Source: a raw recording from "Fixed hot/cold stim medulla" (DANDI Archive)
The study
Optical planes through the hindbrain of live larval zebrafish were imaged one after another, each during its own run of the same roughly 18 min temperature sequence, to ask how neurons of the medulla represent hot and cold stimuli.

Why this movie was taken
It is one plane (index 7) of fish 72, 5 days post fertilisation, nac -/-; Elavl3-H2B:GCaMP6s, in a collection covering many planes and fish; it was not chosen for what it shows. One grey panel shows nuclear GCaMP6s: each small spot is a nucleus, brighter when its neuron is active. The plane is aimed at the medulla but may include neighbouring regions. Approximate water temperature: about 25 °C at start; cooling to 19.7 (30-80 s); back to 24.7 by 107 s; warming in steps to 33 (140-229 s); slow drift to 31.5; cooling to 19.6 (319-418 s); near 18.5 until 498 s; about 25 (544-628 s); 31.7 (665-734 s); cooling to 25.7 by 811 s; 18.7-19.3 (922-971 s); 28.4 by 1024 s; 25.9 at 1053 s; then 29.3. Clip 0-1068 s, 171 frames, each a 6.3 s average, hiding faster events. Pixels 0.893 µm; fixed contrast, light smoothing, no motion or bleaching correction; orientation may be rotated or mirrored.

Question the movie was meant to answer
Does the activity of neurons in this plane change with water temperature, and if so, where and when?

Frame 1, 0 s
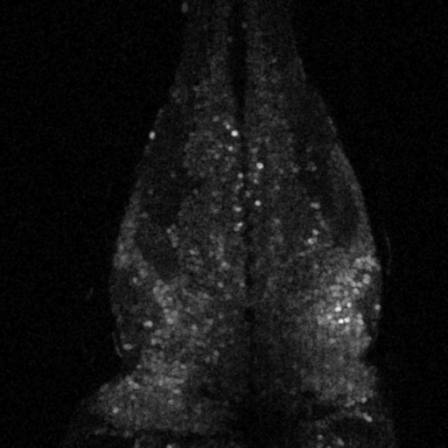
The medulla, the caudal hindbrain, is shown here in a living larva. It narrows toward the spinal cord at one end and widens toward the rostral hindbrain, probably including cerebellum, at the other. Its two halves meet at a nucleus-poor midline, and the dark lateral territories are probably neuropil, where axons and dendrites meet and the nuclear reporter is absent. In larval zebrafish, trigeminal and other somatosensory neurons detect water temperature and pass it to hindbrain circuits. Other work there has found cells that follow heat or cold level, cells that respond to the change itself, and cells linked to swimming. When a neuron fires, calcium enters, spreads to the nucleus and brightens H2B:GCaMP6s, which fades over several seconds. The experiment steps the water between roughly 18 and 33 °C to find which cells follow which feature.

At about 25 °C, before the first cooling, most medullary nuclei are dim, with scattered bright ones beside the midline and a few in lateral groups. The brightest cluster sits laterally on one side of the rostral hindbrain, with a weaker counterpart opposite. That asymmetry may be ongoing activity, but a tilted plane or uneven expression could also produce it. A single frame cannot separate firing from high resting fluorescence, so this is only the baseline.

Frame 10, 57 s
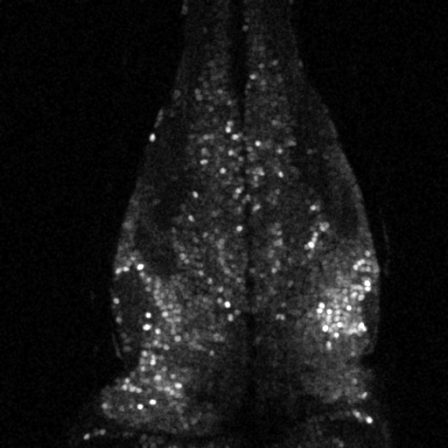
Cooling is accompanied by a growing, bilateral recruitment of hindbrain neurons. The brightest rostrolateral cluster gains active nuclei from about 25 s, near or slightly before the approximate start of cooling, and keeps gaining them through 57 s as the water falls toward 20 °C. Lateral and more rostral groups on the opposite side join mostly between 38 and 57 s, along with scattered medullary nuclei beside the midline. Nuclear calcium builds and decays slowly, so this gradual rise could reflect sustained firing or repeated bursts.

Cold-excited sensory input is a plausible drive, but release from warm-driven inhibition, arousal or swimming could also recruit these cells. Cold level and falling temperature cannot yet be separated. The short lateral chain of medullary nuclei was already bright by 13 s, so its initial rise was not caused by this cooling. Nuclei also look sharper and some tissue borders shift, so slight focal drift may contribute, though it would not easily explain the progressive recruitment on both sides.

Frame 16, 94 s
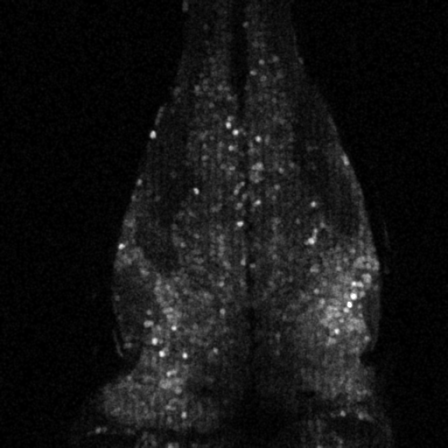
The cooling-recruited hindbrain population reaches its peak and then loses most of its activity signal as the water begins to rewarm. The brightest rostrolateral cluster keeps adding active nuclei until about 69-75 s, near the coldest point. It dims clearly by 82 s, and by 94 s it is little above its pre-cooling level. The opposite lateral and more rostral groups fall over the same period. Nuclear calcium clears slowly, so this decline is compatible with firing dropping once cooling stops or cold drive weakens. Cold level and falling temperature still cannot be separated, because the cold was barely held.

The medulla itself follows the same course. Summed signal from nuclei beside the midline roughly doubled between the start and 69 s, and is back near its starting level by 94 s. The nuclei that stay visible, including part of the short lateral chain, are probably those with high signal before cooling began. The cold response is therefore not confined to the cluster. Nuclei blur and different ones appear along the lateral margins, but the anatomy still largely matches the pre-cooling plane, so focal drift probably accounts for only part of the loss. The next cooling will test whether the same cells return.

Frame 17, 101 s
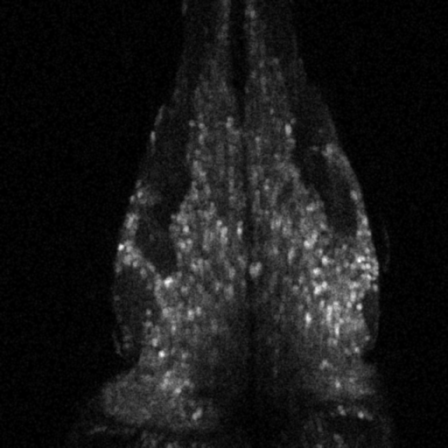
The brain has most likely moved within the imaging plane as the water nears 24 °C, so most of this change cannot be read as neurons switching on. Within one 6 s average, the scattered bright nuclei beside the medullary midline disappear and a different set appears. The lateral neuropil gains sharp, nucleus-lined borders on both sides, and anatomy like that cannot be redrawn by calcium. Many nuclei are also stretched along the body axis, as expected if the tissue moved during averaging. A swim or struggle against the mount is the likelier cause, because two neighbouring planes of this fish, run through the same temperature sequence, have no matching jolt at this moment (their next ones come near 113 and 138 s). A purely thermal shift of the preparation should recur on schedule. The tail is not visible to decide.

The rostrolateral cluster and parts of its opposite counterpart now hold many bright nuclei. Some may be truly active, perhaps through movement-related or rewarming drive, but newly exposed cells could look the same.

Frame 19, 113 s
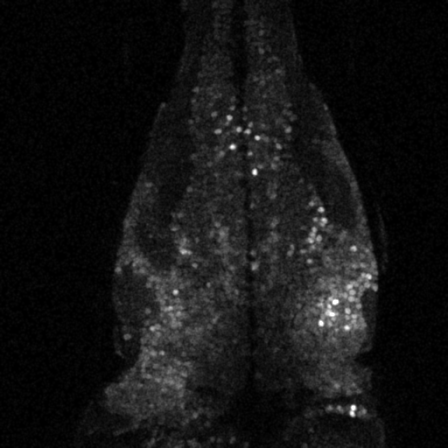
The hindbrain recovers from the jolt, but the imaged layer does not return to where it was: it begins to slide to another depth. By 107 s the nuclei are round again, so fast movement has stopped. By 113 s the sharp neuropil borders have softened and scattered bright medullary nuclei are again visible beside the midline, with a chain of nuclei along the lateral medulla on one side. The anatomy nevertheless matches the opening plane less well at 113 s than it did at 94 s, and looks increasingly like the adjacent plane of this fish. So a quick jolt, probably a swim or struggle, is followed by a slower drift that may be thermal expansion after rewarming. The chain seen here may include different nuclei from the earlier one.

Several nuclei in the rostrolateral cluster are bright, while much of the opposite side is dim. The cluster may be active again, perhaps from arousal, movement-related input or the preceding rewarming, because the water has just levelled near 25 °C. A changed plane could also have brought other cells of the same population into view. Its signal is well below the cold peak, which favours a real loss of the cooling response.

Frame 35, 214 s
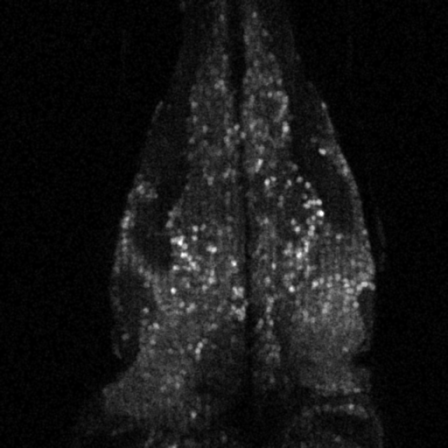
The core of the rostrolateral cluster falls quiet as the water warms, while nuclei along its lateral edge respond differently. Core nuclei stay bright through 132 s at about 25 °C, begin to weaken by 138 s and are low by 145-151 s, early in warming. The edge instead brightens from 145 s to a peak near 157-163 s as the water warms towards 30 °C, fades while it slips back to 28.8 °C, and brightens again at 201-207 s when warming resumes. Many of the same edge nuclei appear both times, so they may follow rising temperature. However, the brain also drifts to another depth between 157 and 189 s, which could hide core cells and expose edge cells. Core brightness at 113-132 s still argues against a response to cold alone; fading movement-related activity also fits.

At 214 s, at roughly 32 °C, the tissue jerks and many nuclei light up in both lateral chains and beside the rostral midline. Sharp neuropil borders and stretched nuclei show displacement. Two neighbouring planes jerk at this same moment in their own runs, so strong heat may reliably provoke a struggle, although a switch in the flow could do the same. This frame cannot separate recruited sensory or motor neurons from newly exposed cells.

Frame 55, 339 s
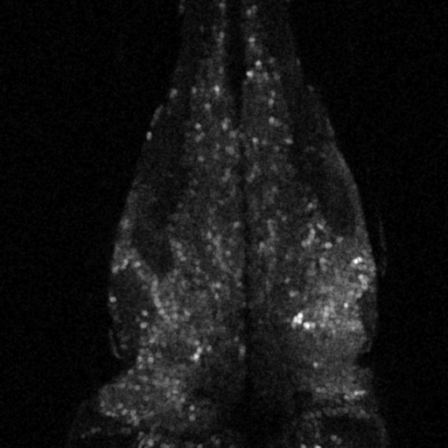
Warm water appears to drive two kinds of hindbrain response. Paired lateral chains are strongly bright at 214-233 s near 33 °C, then fall to less than half by about 270-290 s while the water stays near 32 °C, close to their level before the heating. Their nuclei are round at 232 s and some dim in place, so they were probably recruited briefly rather than by heat level. Heat onset or a struggle could explain this; both neighbouring planes of this fish also show a transient in the left-hand or both chains at this heating. A returning focal plane contributes to the fade.

A tight rostral group beside the lateral cluster brightens from about 220 s, is clear by 245 s and persists to 339 s, with a smaller pair opposite. It stays bright while the plane returns most of the way to its opening depth, where the group was not visible at 25 °C. Depth change is therefore an unlikely explanation, and sustained warmth a good one; loss in the cold would test it. Renewed stretching at 295 s signals another movement, and the chains flare again to about 308 s and fade by 333 s, again tying them to movement.

By 339 s, early in cooling, the rostrolateral cluster is brightening slightly. If this continues, falling temperature is a likelier drive than absolute cold.

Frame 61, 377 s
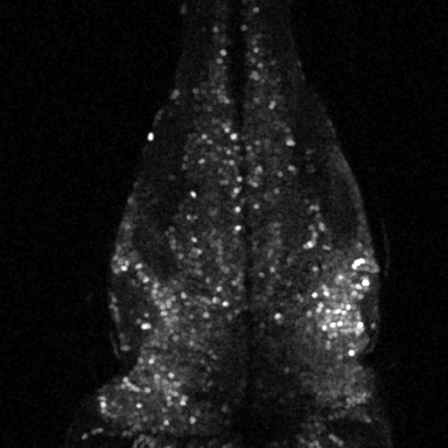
Falling temperature again recruits the rostrolateral cluster, and the putative warm cells shut off as it does. From 346 s the cluster gains bright nuclei steadily, and by 364-377 s it is densely active. The opposite lateral chain and more rostral group follow more weakly. The water is only partway down, probably in the mid-twenties, near the starting temperature at which fewer of these nuclei were bright. This repeat therefore favours a response to cooling itself, or release from warm-driven inhibition, over absolute cold. The coming hold near 18.5 °C will test whether it adapts.

The tight warm group holds until about 352 s, dims at 358-364 s and is gone by 371 s, while its smaller opposite pair fades on a similar schedule. Paired loss supports sustained-warmth coding. However, nuclei sharpen throughout the plane and scattered cells reappear beside the medullary midline, so returning focus probably contributes to both gains and losses. It cannot easily explain the cluster's progressive brightening after 364 s, when the anatomy is nearly stable.

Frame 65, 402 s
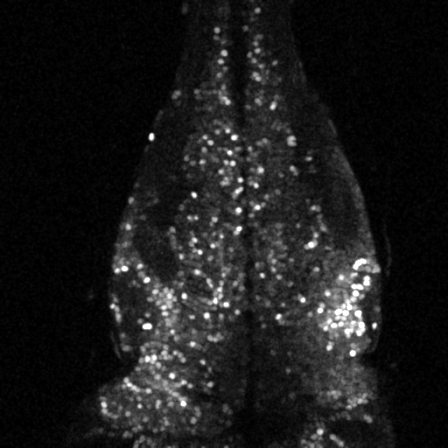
The cooling response deepens and spreads as the water falls to about 21-22 °C. Nuclei in the rostrolateral cluster brighten steadily in nearly the same positions, so activity is still building 80 s into the ramp. Continued firing probably adds calcium faster than the nuclei clear it, although cold water can itself slow clearance and modestly brighten the indicator.

The more rostral group on the opposite side has been brightening gradually since about 346 s and keeps gaining nuclei at 396-402 s. It runs roughly 10-15 s behind the cluster in this ramp, but it did not lag in the first cooling, so a need for colder water is not established.

Medullary nuclei on both sides of the midline are recruited strongly too, reaching into the caudal columns: their summed signal is now about three times its level at 339 s. The dim tissue background has risen by much less, so indicator brightening alone is not enough. Neighbouring planes of this fish, and a plane from another fish, show the same rise in this cooling. This is therefore probably a real, widespread cold response of the medulla. A nucleus-lined oval emerging in the rostral medulla opposite the cluster points to some depth drift as well. The putative warm group remains undetectable, as expected if it follows warmth.

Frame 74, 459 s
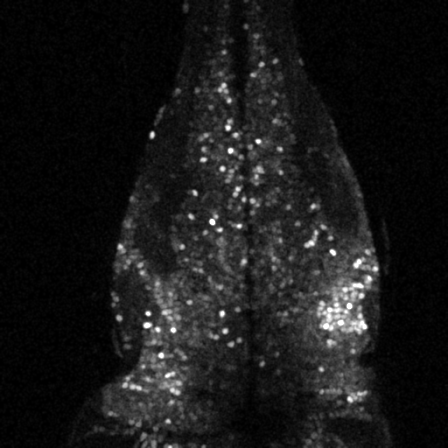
The hindbrain's cooling response relaxes from a peak to a sustained plateau as the water levels off near 19-19.5 °C. The rostrolateral cluster is brightest at about 415-421 s, around the end of the ramp, then loses roughly a quarter of its signal by 440 s, in core and lateral edge alike; the brightest nuclei were off scale at the peak, so the true loss is larger. Its core remains packed with bright nuclei at 459 s, some 40 s into the hold. Nuclear calcium should fade far faster (with another nuclear GCaMP, half-decay was about 2 s in cultured neurons [PMC4244806]; this one is probably slower), so this suggests continued firing. My preference at 377 s for cooling itself over absolute cold was too strong; these cells probably combine both.

The more rostral group opposite also peaks at 415-421 s and falls further, by nearly half at 440 s, but then holds at about four times its level in the warm. It adapts more than the cluster without switching off. The caudal medullary columns barely dim, while rostral midline nuclei fade and the nucleus-lined oval disappears, so depth drift probably adds to the rostral losses. Different nuclei also appear within the cluster, so individual cells cannot all be followed. Rewarming after 498 s will test the cluster's dependence on cold.

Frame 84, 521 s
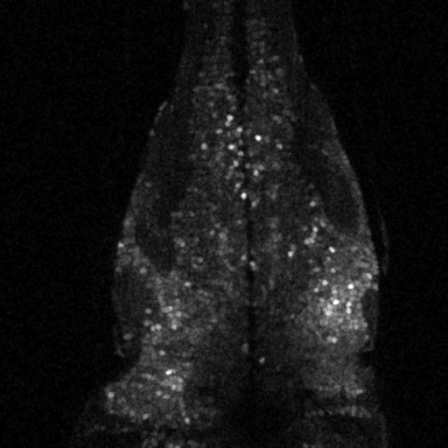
The cold-recruited hindbrain keeps signalling through the hold, then falls silent as the water rewarms. The rostrolateral core stays packed with bright nuclei in nearly fixed positions through 490 s, over a minute after the ramp ended. That is far longer than nuclear calcium should linger, even in the cold, so these cells probably fire tonically with cold level, in addition to responding to cooling. The caudal medullary columns and, more weakly, the opposite rostral group are sustained too. The plane late in the hold again largely matches the opening anatomy, and about half of the bright caudal nuclei lie over nuclei also visible at the start, now roughly twice as bright; drift therefore does not explain them.

By 503-509 s, just after rewarming starts, the cluster thins, especially along its lateral edge, and by 521 s it has lost about half its signal or more. The medulla and opposite groups fall with it. The short lateral chain weakens but the overall anatomy still largely matches, despite a slight shift toward the spinal cord, so most of this looks real: cold drive weakening, or warm-driven inhibition returning. At 21-22 °C the cluster is much weaker than at the same temperature on the way down. Faster calcium clearance in warmer water could add to the fall.

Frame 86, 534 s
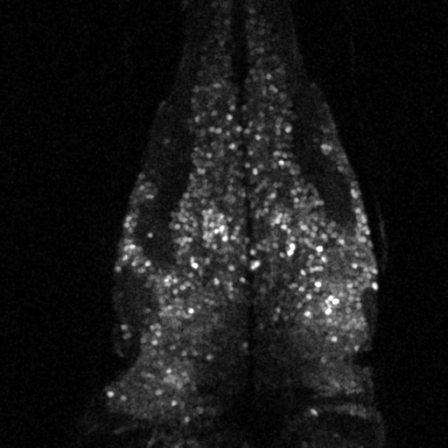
The hindbrain moves again as the water rewarms to roughly 23 °C, and a broad bilateral set of neurons appears active just afterward. At 528 s nuclei smear along the body axis, as at 101 s; both episodes came during rewarming from cold, so a rewarming-triggered swim or struggle is plausible. Thermal shift of the mount fits less well, because the adjacent plane of this fish jolts about 13 s later in its own run and another has no clear jolt here.

By 534 s nuclei are round, and many stand out in paired groups beside the medullary midline and along both lateral margins. The sharper, nucleus-lined neuropil shows that depth has changed, exposing many of these cells. Unlike at 101 s, some familiar midline nuclei remain, and a few nuclei in the rostral medulla already visible at 521 s are now brighter. Some activation is therefore probably real, from motor drive, arousal or rising temperature. The rostrolateral cluster keeps several bright core nuclei, so its cold signal has not fully switched off.

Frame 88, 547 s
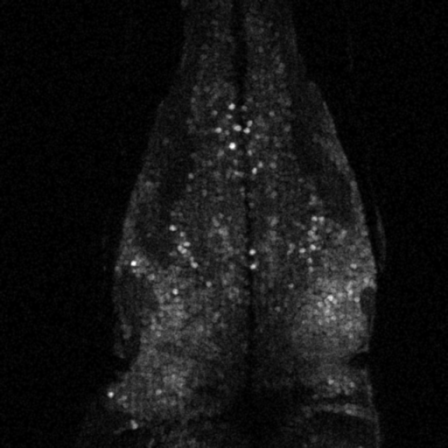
The bilateral burst of hindbrain activity subsides within about 12 s as the water reaches 25 °C, while the imaged layer slides to a different depth. At 540 s the paired groups beside the rostral medullary midline and the nuclei along both lateral margins are still recognisable in place, but much dimmer. A fade at unchanged positions fits nuclear calcium clearing after a brief burst, supporting some real activation at 534 s, probably linked to a struggle or arousal rather than sustained temperature coding.

The plane is not returning to its usual level: by 547 s it resembles the offset plane seen after the first warming, near 172-189 s, more than the plane at 521 s. The paired lateral chains visible now appeared at that depth before, so their presence need not mean new firing. This slower slide after rewarming is probably thermal.

The rostrolateral cluster also loses most of its bright core, leaving a few moderately bright nuclei over diffuse signal. It was already falling at 503-521 s, before the jolt, so its cold drive has probably weakened. How low it now is cannot be judged, because the depth change hides some of its cells.

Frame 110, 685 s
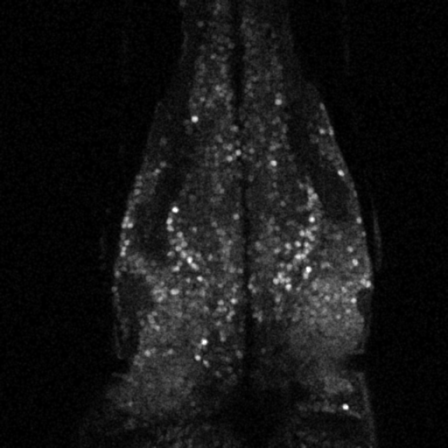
Warming again quiets the core of the rostrolateral cluster while the paired lateral chains light up. At a steady 25 °C a modest set of core nuclei returns by 572-603 s. The plane is sliding back to its usual depth then, so part of this return is re-exposure. The core dims through 616-641 s and is low by 660-685 s, near its level in the first heating, which fits warm suppression. The lateral edge does the opposite: it brightens from 641 to 654 s as warming starts, largely with the nuclei that brightened in the first warming. Those nuclei may follow rising temperature, although drift recurs at the same phase. A broader bilateral brightening at 591 s, with sharpened neuropil, is gone by 616 s and accompanies a movement at constant temperature.

At 660 s, near 31 °C, the brain jerks and nuclei line both chains along the neuropil; many remain bright and round at 685 s, when it moves again. Both neighbouring planes of this fish jerk at about this moment too, so heat may provoke a struggle. The chains could be heat-driven, movement-related, or exposed by displacement, since the plane now resembles the adjacent one. Fading during the hold would argue against coding of heat level. The small pair of putative warm cells reappears by 679-685 s; I cannot yet identify the larger tight group.

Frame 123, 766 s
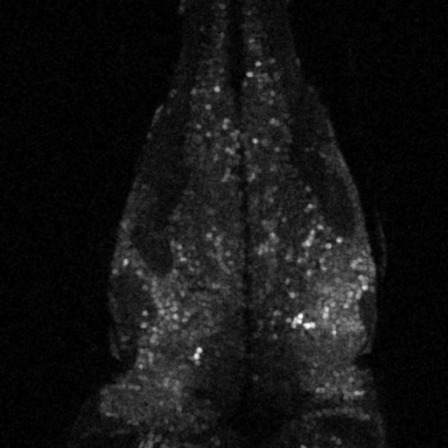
The tight warm group beside the rostrolateral cluster returns, supporting a sustained-warmth response. A few of its nuclei emerge by 691-697 s, the group is clear by 710 s, and it stays bright through 766 s, when the cooling water is probably still near 29 °C. Its smaller opposite pair is visible throughout. The delay after warming began suggests slow recruitment, although depth drift may have hidden the main group earlier. The group holds while the plane drifts most of the way back to its usual depth, at which it was not visible at 25 °C, so exposure alone is unlikely.

The paired lateral chains fade to roughly half to two-thirds of their peak by 723 s in steady heat, as in the first heating. They then flare again at 729 and 742 s, together with many nuclei beside the medullary midline and slight tissue movement, before dropping by 766 s to about their level before heating. The chains therefore do not simply encode heat level; renewed bouts of movement or arousal in the heat would explain the repeated flares. Returning depth also contributes to their loss.

The cluster's lateral edge is bright at 691-704 s, so warmth does not fully silence it. A few core nuclei stand out again by 760-766 s, resembling the early cooling response at 339 s.

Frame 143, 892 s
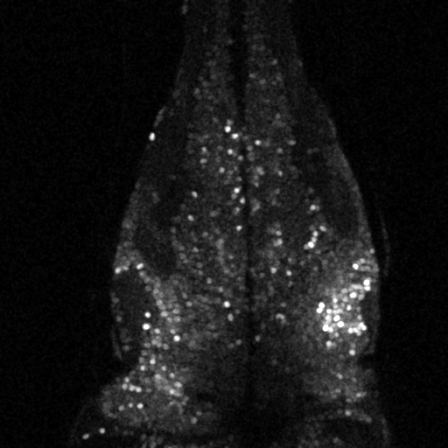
The warm and cooling-responsive hindbrain populations change over in sequence. As the water returns toward 25-26 °C, the tight warm group and its opposite pair dim in place by 785 s and are undetectable by 810 s. This repeats their earlier shutdown and strengthens the case for sustained-warmth coding, although the changing medullary midline pattern shows that returning depth may contribute.

The rostrolateral cluster gains core nuclei by 810 s and stays moderately active through 848 s, probably because mild temperature releases it from warm suppression. It then strengthens from 867-873 s and becomes densely active by 892 s, consistent with the renewed cooling toward 19 °C. The short lateral chain and nearby midline nuclei hold position, and the anatomy closely matches the opening plane, so drift cannot easily explain this surge.

The opposite rostral and lateral groups brighten in step, no more than about 5 s behind, so the earlier impression of a consistent lag is weak. Medullary nuclei also brighten by 892 s, as they did in both earlier coolings, and probably belong to the same cold response; arousal or temperature effects on the indicator may add a less specific component.

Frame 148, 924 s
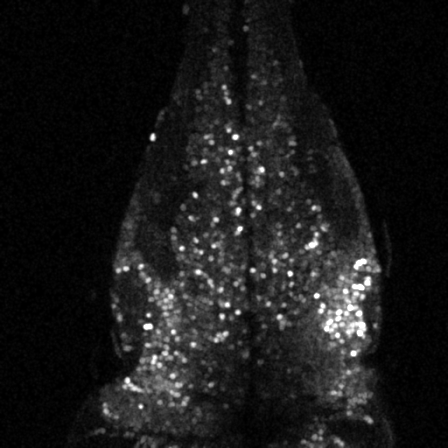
The rostrolateral cluster stays strongly recruited as cooling nears its end at about 19 °C. Its core is bright throughout, while nuclei along its lateral and caudal edges are added mainly at 905-911 s, so this looks like continued cold drive reaching more cells rather than a new onset. As in the long cooling, whether the core outlasts the ramp will test tonic cold coding.

The medulla joins more broadly. Nuclei on both sides of the midline emerge from 905 s, and many persist and brighten to 924 s, so that the rostral midline signal is about double its value at 892 s. The same late spread into the medulla came in the long cooling, again after the cluster had half-risen, and it recurs in neighbouring planes of this fish and in another fish. Deep-cold recruitment is therefore the main reading, with arousal possible. A curved row of nuclei also appears in the rostral medulla opposite the cluster, resembling the oval seen at 402 s, and some far-rostral nuclei disappear, so a modest depth shift recurs with cooling and adds or removes some cells. The short lateral chain stays in place. The opposite lateral and rostral groups keep gaining signal until about 911-924 s.

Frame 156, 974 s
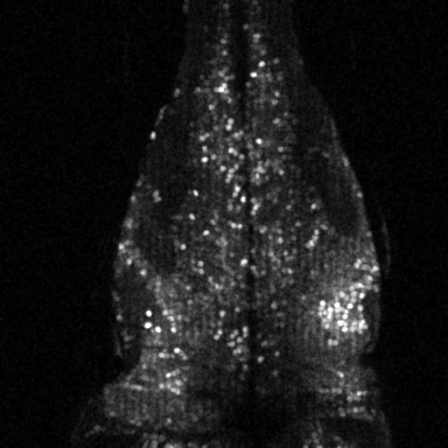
The rostrolateral cluster keeps firing through the cold hold, passing the test set at 924 s. Its core remains packed with bright nuclei to 974 s, about 50 s after cooling ended and far longer than nuclear calcium should linger, so tonic cold coding is now supported twice. Core and lateral edge both lose about a quarter to a third of their peak signal by 955 s, as they did in the long hold. The cluster as a whole therefore combines a response to cooling with one to cold level, rather than dividing the two between edge and core.

The opposite rostral group fades by nearly half by 955 s and then partly recovers by 967 s, staying well above its 25 °C level, so it adapts only partially. Some rostral medullary nuclei dim and the curved row disappears, so depth drift contributes.

Caudal medullary columns gain signal throughout, reaching their highest value at 962-974 s, as in the long hold. Late recruitment by prolonged cold is likely, because the anatomy changes little from 942 s. A compact set of nuclei beside the rostral midline, opposite the cluster, emerges at 942 s and fills in by 967 s, with a few across the midline; these may be recruited or exposed. Fine striping at 974 s suggests vibration as rewarming begins.

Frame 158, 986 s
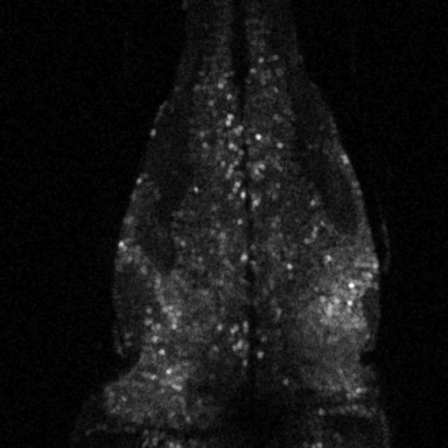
The cold-recruited hindbrain begins shutting down as soon as the water rewarms. Many of the rostrolateral cluster's packed core nuclei have already dimmed by 980 s, and by 986 s most have sunk into a diffuse glow, with only a few still bright. The water is probably only about 21 °C, a temperature at which the cluster was strongly active during the long cooling. Cold level alone would therefore not predict such an early loss; rising temperature probably removes cold drive or engages inhibition. Slow clearance of nuclear calcium would delay the fall, not cause it.

Medullary columns, the caudal nuclei especially, and the opposite lateral group dim together with the cluster. They were recruited by the cold and also fell at this phase in the two earlier rewarmings, so most of their loss is probably physiological too. The short lateral chain, paramedian nuclei and rostral midline set remain recognisable but weaker, shifted a few micrometres caudally, so tissue movement and defocus may exaggerate it somewhat. A nucleus just caudal to the cluster and one nearer the midline brighten against this trend, but two cells cannot establish a warming response.

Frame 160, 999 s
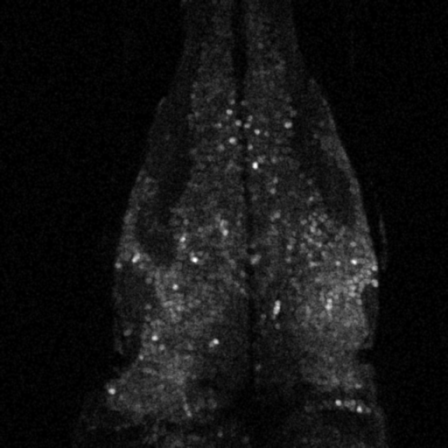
The brain jerks again as the water rewarms to roughly 23 °C, the third such movement during rewarming from cold, after 101 and 528 s. At 993 s nuclei smear along the body axis and the neuropil gains sharp borders. Here the two neighbouring planes of this fish, and a plane from another fish, jolt within about 6 s of the same phase. This steepest rewarming may therefore reliably trigger a swim or struggle, though a repeatable mechanical or thermal shift would look the same. A slower caudal displacement, reaching about 7 µm by 999 s, accompanies it; similar slow shifts follow each earlier warming and are probably thermal.

The medulla also brightens broadly on both sides at 993 s, then mostly dims by 999 s as nuclei become round. Brief motor or arousal activity may contribute. However, the short lateral chain and rostral midline set are missing at 999 s, and different nuclei appear caudomedial to the cluster, so the plane has not returned and cells cannot be compared directly. An elongated group near the rostral midline, faint in place at 986 s, is a better candidate for real activation.

The rostrolateral cluster keeps only a few bright core nuclei and some along its lateral edge, consistent with continuing loss of cold drive, though depth exaggerates it.

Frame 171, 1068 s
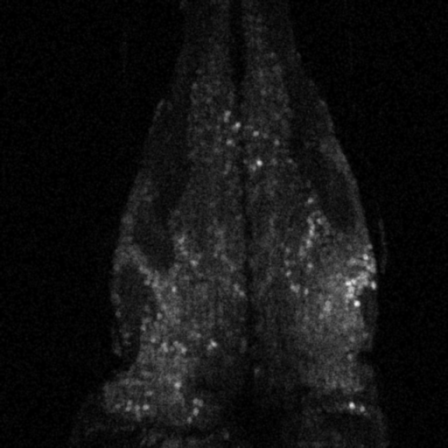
The jerk during rewarming is followed by another flare of the paired lateral chains, while the rostrolateral cluster stays mostly quiet. Both chains are bright by 1005-1011 s, then decline steadily through 1037 s although the water stays near 28 °C until 1024 s. The imaged layer is offset towards the adjacent plane over most of this time, so exposure contributes to their appearance, but less to their fade. They have flared after other movements too, including one near 23 °C at 534 s. A response to movement, arousal or heat onset therefore fits better than coding of heat level.

The cluster is mostly diffuse at 1024-1037 s and regains a few bright core nuclei at 1043-1050 s as the water falls towards 26 °C. The plane slides back to its usual depth over exactly this interval, so mild cooling cannot be credited with confidence; the core's dimming at 1056-1062 s, once warming resumes and with the anatomy nearly restored, is more trustworthy. At 1062-1068 s the lateral edge brightens with warming, largely the same nuclei as in earlier warmings, although renewed drift limits that comparison.

Overall, activity does change with temperature: cold recruits the cluster and much of the medulla, and the small warm group is also repeatable.

